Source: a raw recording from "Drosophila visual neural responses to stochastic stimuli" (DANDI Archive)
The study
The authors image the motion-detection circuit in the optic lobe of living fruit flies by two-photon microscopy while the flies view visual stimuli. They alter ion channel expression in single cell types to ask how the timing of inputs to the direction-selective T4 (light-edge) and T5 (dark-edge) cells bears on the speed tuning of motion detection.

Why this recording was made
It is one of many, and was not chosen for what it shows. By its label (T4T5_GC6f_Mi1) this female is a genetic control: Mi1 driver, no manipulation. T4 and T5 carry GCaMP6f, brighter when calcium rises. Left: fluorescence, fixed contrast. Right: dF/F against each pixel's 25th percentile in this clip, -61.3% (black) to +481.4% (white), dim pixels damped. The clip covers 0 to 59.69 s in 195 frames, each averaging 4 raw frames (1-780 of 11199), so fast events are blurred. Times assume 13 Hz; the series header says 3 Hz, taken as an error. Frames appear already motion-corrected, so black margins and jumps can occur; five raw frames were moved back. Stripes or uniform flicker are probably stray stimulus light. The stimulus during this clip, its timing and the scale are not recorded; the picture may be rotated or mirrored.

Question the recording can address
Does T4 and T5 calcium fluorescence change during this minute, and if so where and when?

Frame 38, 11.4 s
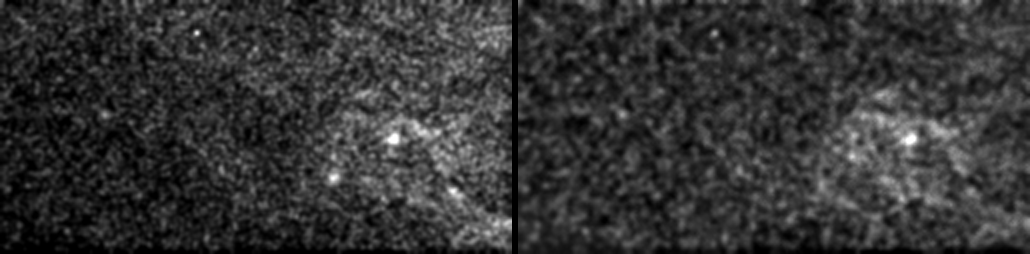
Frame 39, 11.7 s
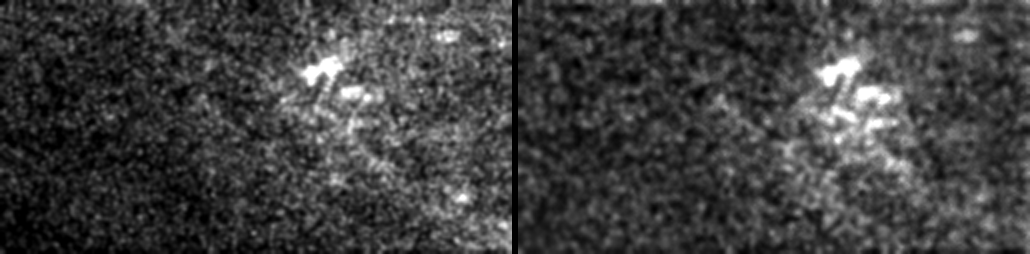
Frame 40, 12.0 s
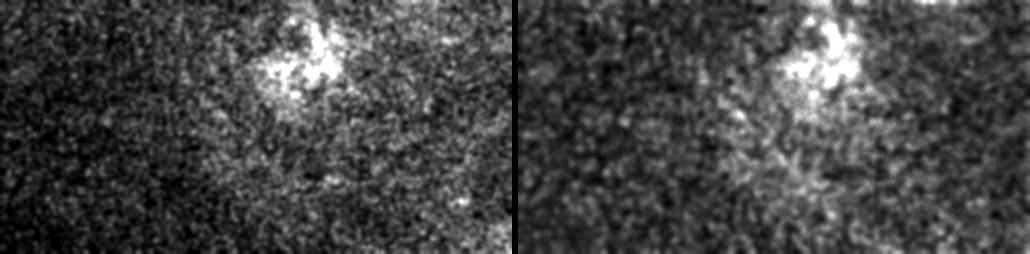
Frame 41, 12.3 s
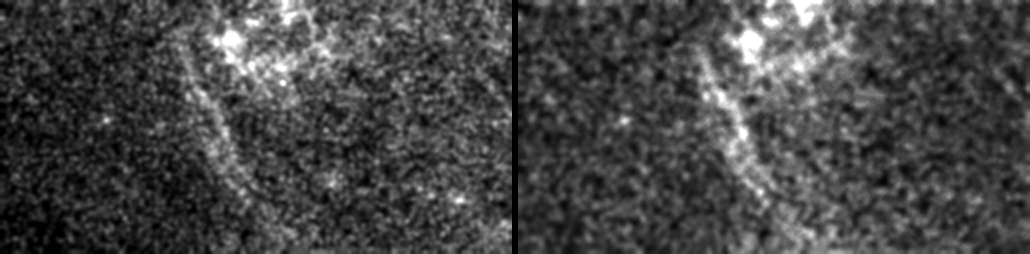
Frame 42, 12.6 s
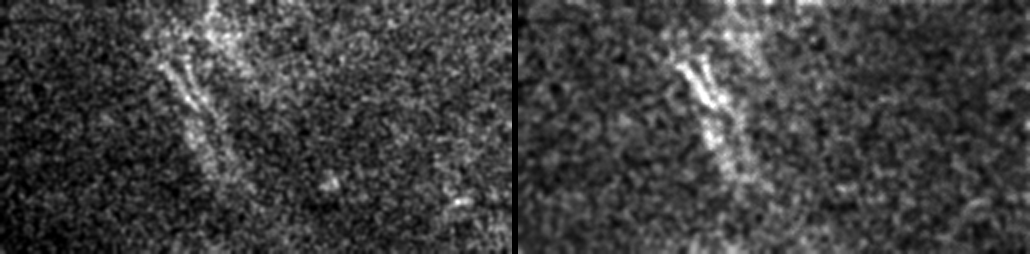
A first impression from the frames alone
Sweeps in opposite directions light largely separate sets of T4/T5 processes within one imaging plane. The frames show bouts 1 and 2 travelling from the brighter to the dimmer neuropil, and bouts 3 and 4 the reverse. The earlier notes measured about 38% of bout 2's area as already lit in bout 1, and about two thirds of bout 4's in bout 3. Overlap between the two directions was near or below chance. In other work, T4/T5 axons sort by preferred direction into lobula plate layers, so segregation is expected. Here it appears within a single minute, without a stimulus record, and finely interleaved. Inference: opposite-tuned axons lie side by side in this plane, and the change of light polarity within each pair hardly changes the set. If so, T4 and T5 terminals of one direction share locations. Slow focal drift between the pairs is the main rival explanation, because each pair is also close together in time.

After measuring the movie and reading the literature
Opposite sweeps light neighbouring bands of fly neuropil
Activity sweeping one way and then the other through the brighter part of a fly's visual brain lights two neighbouring parallel bands, as the known layered map of motion direction predicts; whether the dimmer part beside it separates them too cannot be settled from this clip.

What cannot be tested comes first. Each sweep direction and light polarity appears once in this minute, in fixed order. Whether the same terminals return on later sweeps, the decisive test, needs the rest of the recording and the stimulus log.

T4 and T5 are the fly's first direction-selective cells. Their axons are known to sort by preferred direction into four layers of the lobula plate, T4 and T5 of one direction together. The first reader saw opposite sweeps lighting different processes and called the sets finely interleaved.

The sweeps are there. Bouts 1 and 2 travel leftward, bouts 3 and 4 rightward. Same-direction bouts share 36-37% of their most active tenth of pixels, opposite ones 6-12%, chance being about 10%. In the brighter, right neuropil, opposite bouts share 0-2%. The active zones are two parallel bands displaced across the direction of travel, not interleaved axons. Two adjacent lobula plate layers is the natural reading; the identity of the neuropil is inferred.

For the light bouts, the displacement occurs in main and in four of the five other flies, by 17 to 30 pixels and in the same sense, though one has a poorly defined axis; the fifth responds too weakly. Overlap falls to chance in main and two of those four; the other two overlap more (0.34 and 0.21). For the dark bouts only two of six movies show the displacement clearly.

Several measurements go against the claim. In the dimmer, left neuropil separation is not shown, and my initial finding of overlap there depends on where the line is drawn. In the right neuropil, sharing between bouts 1 and 2 is only p 0.08-0.13 under a stricter null, although bouts 3 and 4 hold at 0.01 or below. Zero overlap of opposite bouts is not significantly below chance. Fine detail of same-direction bouts matches poorly, so sharing by T4 and T5 is suggested at the scale of a band, not of a terminal.

Focal drift is real and partly survives registration. It probably reduces overlap between early and late bouts. It is unlikely to be the main cause: bouts 2 and 3 are the closest pair in time yet overlap at chance, and three other flies with steady images show the same band shift. Averaging four raw frames blurs along travel and cannot move a band across it.

All six recordings share one timetable of background light. I infer a common moving-edge stimulus, of the kind used elsewhere to sort T4/T5 terminals. Direction zones in the lobula plate have been imaged before. The source paper could not be opened. This is another instance of a textbook map.

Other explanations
1. Focal drift is the main cause in this clip (about 12%). For: drift is large and partly axial; quiet blocks bracketing B2-B3 correlate a little less (0.58) than those bracketing B1-B2 (0.69) or B3-B4 (0.65), spots masked. Against: consecutive blocks change evenly (0.76, 0.73, 0.74, 0.74), B2-B3 is the closest pair in time (34 frames against 38 and 39) yet at chance, and the same band shift occurs in rec_15983234, rec_15982690 and rec_15982964, whose quiet images stay at r 0.93-0.98. Drift surely lowers B1-B3 and B1-B4 overlap somewhat.
2. Stray stimulus light (under 2%): a near-uniform step, removed by the frame median; it cannot form displaced bands.
3. Adaptation of one common set (about 3%): would weaken B3 in B1's band, not light a new band.
4. Sweeps through different visual field (about 5%): would shift activity along the travel axis; the shift is across it.
5. Processing (under 3%): each frame averages 4 raw frames, which smears a wave along its travel; the maximum over a bout sums frames and inflates area. Neither produces a shift across the axis, which is also seen in single frames (39-41 against 113-115). Fluorescence, not the dF/F panel, was analysed. The 780-of-11199 excerpt is why there is only one trial per condition.

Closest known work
Nearest: PMC5047565 (opened passages). Two-photon imaging of T4/T5 terminals; the four cardinal directions activate specific sublayers of the lobula plate, mapped in its Fig 1C by caption. Same: separate adjacent zones for different directions in one plane. Differs: GCaMP5 and gratings, so light and dark edges are not separated.
PMC5582866 (opened passages): states that T4 and T5 project by preferred direction to four layers, front-to-back (layer 1) beside back-to-front (layer 2), citing Maisak et al. 2013. This is the explanation offered here.
PMC13211874 (opened passages): T4/T5 recordings begin with ON and OFF edges in four directions to select terminals; same kind of stimulus as inferred here.
PMC5997761 and PMC6361130: abstracts only. Maisak et al. 2013 not available.
Left as new: nothing beyond another instance.

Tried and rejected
Fine interleaving: rejected by band profiles. Overlap set by elapsed time alone: disfavoured, B2-B3. Small misregistration: best shift within 7 px raises high-pass r only to 0.18 (B1-B3) and 0.04 (B2-B3). My own claim of clear overlap in the left neuropil: withdrawn after moving the dividing line. Fifth bout: 3 frames, overlaps B1, B2 and B3 by 0.31, 0.22 and 0.37 at z>6, decides nothing. Quiet pseudo-bouts: 0.3-0.6% of pixels at z>5 against 6-27% in bouts 1-4. Searches found no other report of this recording.

